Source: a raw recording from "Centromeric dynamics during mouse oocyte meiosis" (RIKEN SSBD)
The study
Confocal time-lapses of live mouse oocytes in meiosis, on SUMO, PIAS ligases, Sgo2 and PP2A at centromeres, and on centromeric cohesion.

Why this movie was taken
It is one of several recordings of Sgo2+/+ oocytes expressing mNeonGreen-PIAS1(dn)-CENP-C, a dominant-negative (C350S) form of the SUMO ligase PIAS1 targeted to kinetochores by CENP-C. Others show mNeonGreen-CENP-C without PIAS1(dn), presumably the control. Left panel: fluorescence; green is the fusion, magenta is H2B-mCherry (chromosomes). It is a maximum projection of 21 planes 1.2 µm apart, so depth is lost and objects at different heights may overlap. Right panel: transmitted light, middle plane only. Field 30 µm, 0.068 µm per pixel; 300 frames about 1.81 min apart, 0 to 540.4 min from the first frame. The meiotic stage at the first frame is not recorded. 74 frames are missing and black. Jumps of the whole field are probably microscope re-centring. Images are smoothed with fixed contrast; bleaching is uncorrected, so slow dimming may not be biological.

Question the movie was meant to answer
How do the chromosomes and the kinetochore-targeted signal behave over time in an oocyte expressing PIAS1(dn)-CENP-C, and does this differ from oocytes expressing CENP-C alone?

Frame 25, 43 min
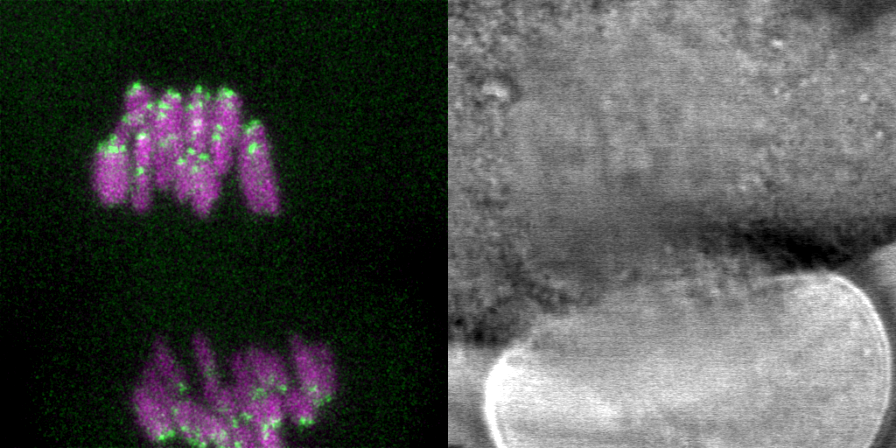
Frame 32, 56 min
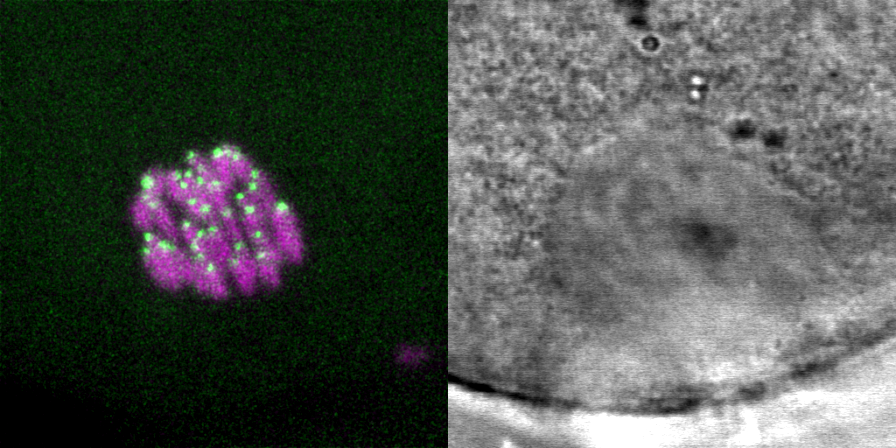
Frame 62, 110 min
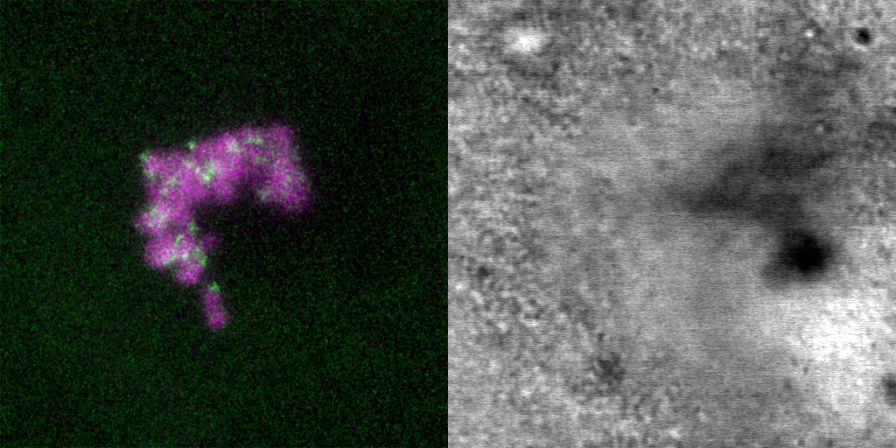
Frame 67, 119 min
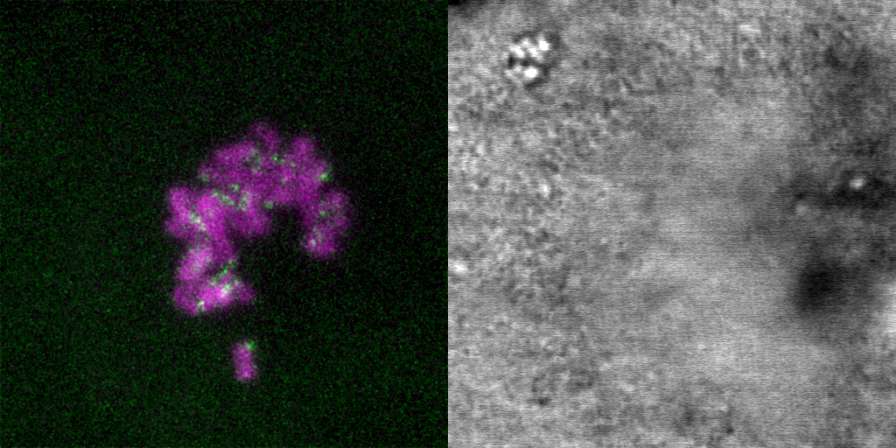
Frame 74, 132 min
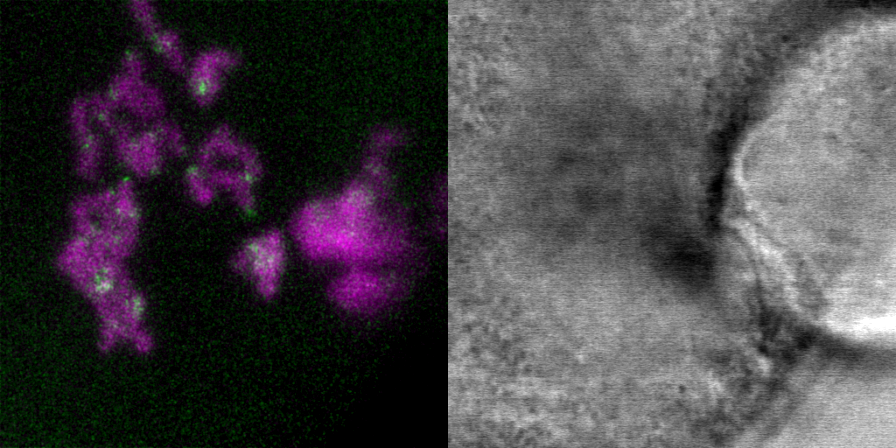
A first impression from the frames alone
Sisters may come apart after anaphase I rather than during it. At 43-56 min some leading ends carry closely paired PIAS1(dn)-CENP-C puncta on thick bodies, and at 92 min a V-shaped body still meets at close puncta. It has become two rods by about 105 min. Many short, single-punctum rods are clear by 154-184 min. Sgo2-deficient oocytes are reported to lose sister pairing in anaphase I. If the delay is real, PIAS1(dn) may leave a weakened or residual linkage (some surviving cohesin or DNA catenation) that yields when meiosis II spindle forces begin. This would differ from complete loss of protection.

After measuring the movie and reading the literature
Sister chromosomes scatter later; timing not resolved
In the three filmed egg cells with a blocked SUMO enzyme at their kinetochores that divided, sister chromatids travelled together through the first division and were seen scattered as single rods between one and three hours later, but the films cannot show whether their link was lost during the division or after it.

Whether sisters lose their link during anaphase I or later cannot be decided here: it needs unprojected stacks, a cohesin marker, Sgo2-/- oocytes and a spindle-force test, none of which these files contain. The one runnable test, pairing of kinetochore puncta against chance, is indecisive.

What is seen is real. In the main oocyte homologs part at about frames 20-22, and the retained chromosomes move as thick or split bodies with puncta at the leading end. They collapse into a ball, a V-shaped body emerges at frames 52-56, a separate rod is present by frame 59, and single rods are scattered by frames 82-86. The same course occurs in 3 of 3 PIAS1(dn) oocytes that divided (main, L1, L4); L7 shows no anaphase in the frames viewed. It occurs in 0 of 2 CENP-C controls, which keep mainly V- or X-shaped bodies.

The preserved link is not established. With the 40 brightest puncta per set, pairing exceeds chance in 0 of 11 main, 0 of 5 L1 and 0 of 8 L4 frames, against 5 of 7 frames of control L3 and 2 of 6 of L8. This does not prove early separation either: raw spacing in L1 and L4 overlaps the controls, L3 sets are less crowded, control spots are brighter, and with all puncta one L1 and one L4 frame do show pairing. The single V has nearest puncta about 0.9-1.0 um apart when first resolved and 1.67 um at frame 56, with a third in line. Maximum projection could create both apparent pairs and the V by overlap, and it shortens distances; missing frames 55, 57, 58 and 60 hide the separation.

Proximity is not cohesion. Sisters pulled to one pole and packed into the telophase mass would look joined even if unlinked. I put this at about 45%, and a weakened surviving link at about 35%. Both predict later scattering. Cause and mechanism are untested, and the two constructs were filmed in different sessions.

The nearest paper opened is PMC8629431: REC8 is lost at anaphase I onset without Sgol2, and kinetochore splitting after telophase I is normal. PMC5612927 reports partial sister separation after Mps1 inhibition, and PMC9858517 gradual, microtubule-driven dispersal after partial Rec8 loss. The source paper was not found; scattering is probably its own Fig. 3C result. Only the delay would be new, and it is not shown.

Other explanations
1) A weakened residual link (cohesin or DNA catenation) survives anaphase I and yields later (the first reader's idea), about 35%. For: joined-looking bodies at frames 21-22, the V at 52-56, spacing in L1 and L4 within the control range, pairing in one frame each of L1 and L4. Against: wide, growing gap in the single V; no pairing above chance in the main oocyte by either test. Neither cohesin nor catenation was imaged.
2) Projection and missing frames create the impression of delay: the V may be two unrelated chromatids overlapping (about 35% for that body; three puncta in line, 1.2 um z-steps). About 12% as the reason for the whole impression.
3) Normal kinetochore splitting after telophase I (PMC8629431), about 3% alone: it may widen puncta spacing, and V/X bodies occur in controls, but it does not give single rods.
4) Something other than lost PIAS1 activity, such as overexpression or session differences (PIAS1(dn) and control movies have different dates in their names, 160911 and 160917), about 5%. Not tested.
F-actin or another restraint holding unlinked sisters together (PMC9858517) is compatible with the leading explanation and was not tested.

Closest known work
Nearest: PMC8629431 (opened by passages): H2B-mCherry and CENP-C live imaging of the same transition; REC8 lost at anaphase I onset in Sgol2-/-; in normal oocytes centromeric REC8 is cleaved after telophase I and kinetochores split. Differs: the words SUMO and PIAS gave no relevant passage, and the passages read describe no delayed separation of dyads.
PMC5612927 (opened by passages): says sisters fall apart in anaphase I without Sgo2; Mps1 inhibition gives single sisters, sometimes already in anaphase I, and wider inter-kinetochore distance in remaining dyads. Same: single chromatids after meiosis I, partial loss of protection. Differs: no PIAS/SUMO block, mostly fixed cells.
PMC9858517 (opened by passages): partial Rec8 depletion gives gradual, microtubule-driven chromatid separation restrained by F-actin. Differs: cohesin removed in metaphase II eggs.
PMC8094117 (seen in search only): yeast Siz1/Siz2 SUMOylate shugoshin Sgo1 in mitosis.
Left as new relative to these: live scattering of single rods in 3 oocytes with PIAS1(dn) at kinetochores, probably already the authors' result. The delay would be new but is not shown.

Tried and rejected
All-puncta detection at 5 noise SD: control frames gave 88-239 peaks, more than possible kinetochores in many, so counts were not comparable; replaced by the 40 brightest per set. Both are reported because they disagree in L1 and L4. Puncta per isolated late body: controls give excess peaks and chromosomes merge, so no single-chromatid percentage is claimed; body counts are used only as a rough guide. Tracking each pair from frame 22 to 103: not possible through the compact stage and missing frames. No Sgo2-/- movie was offered; control L5 was not opened.

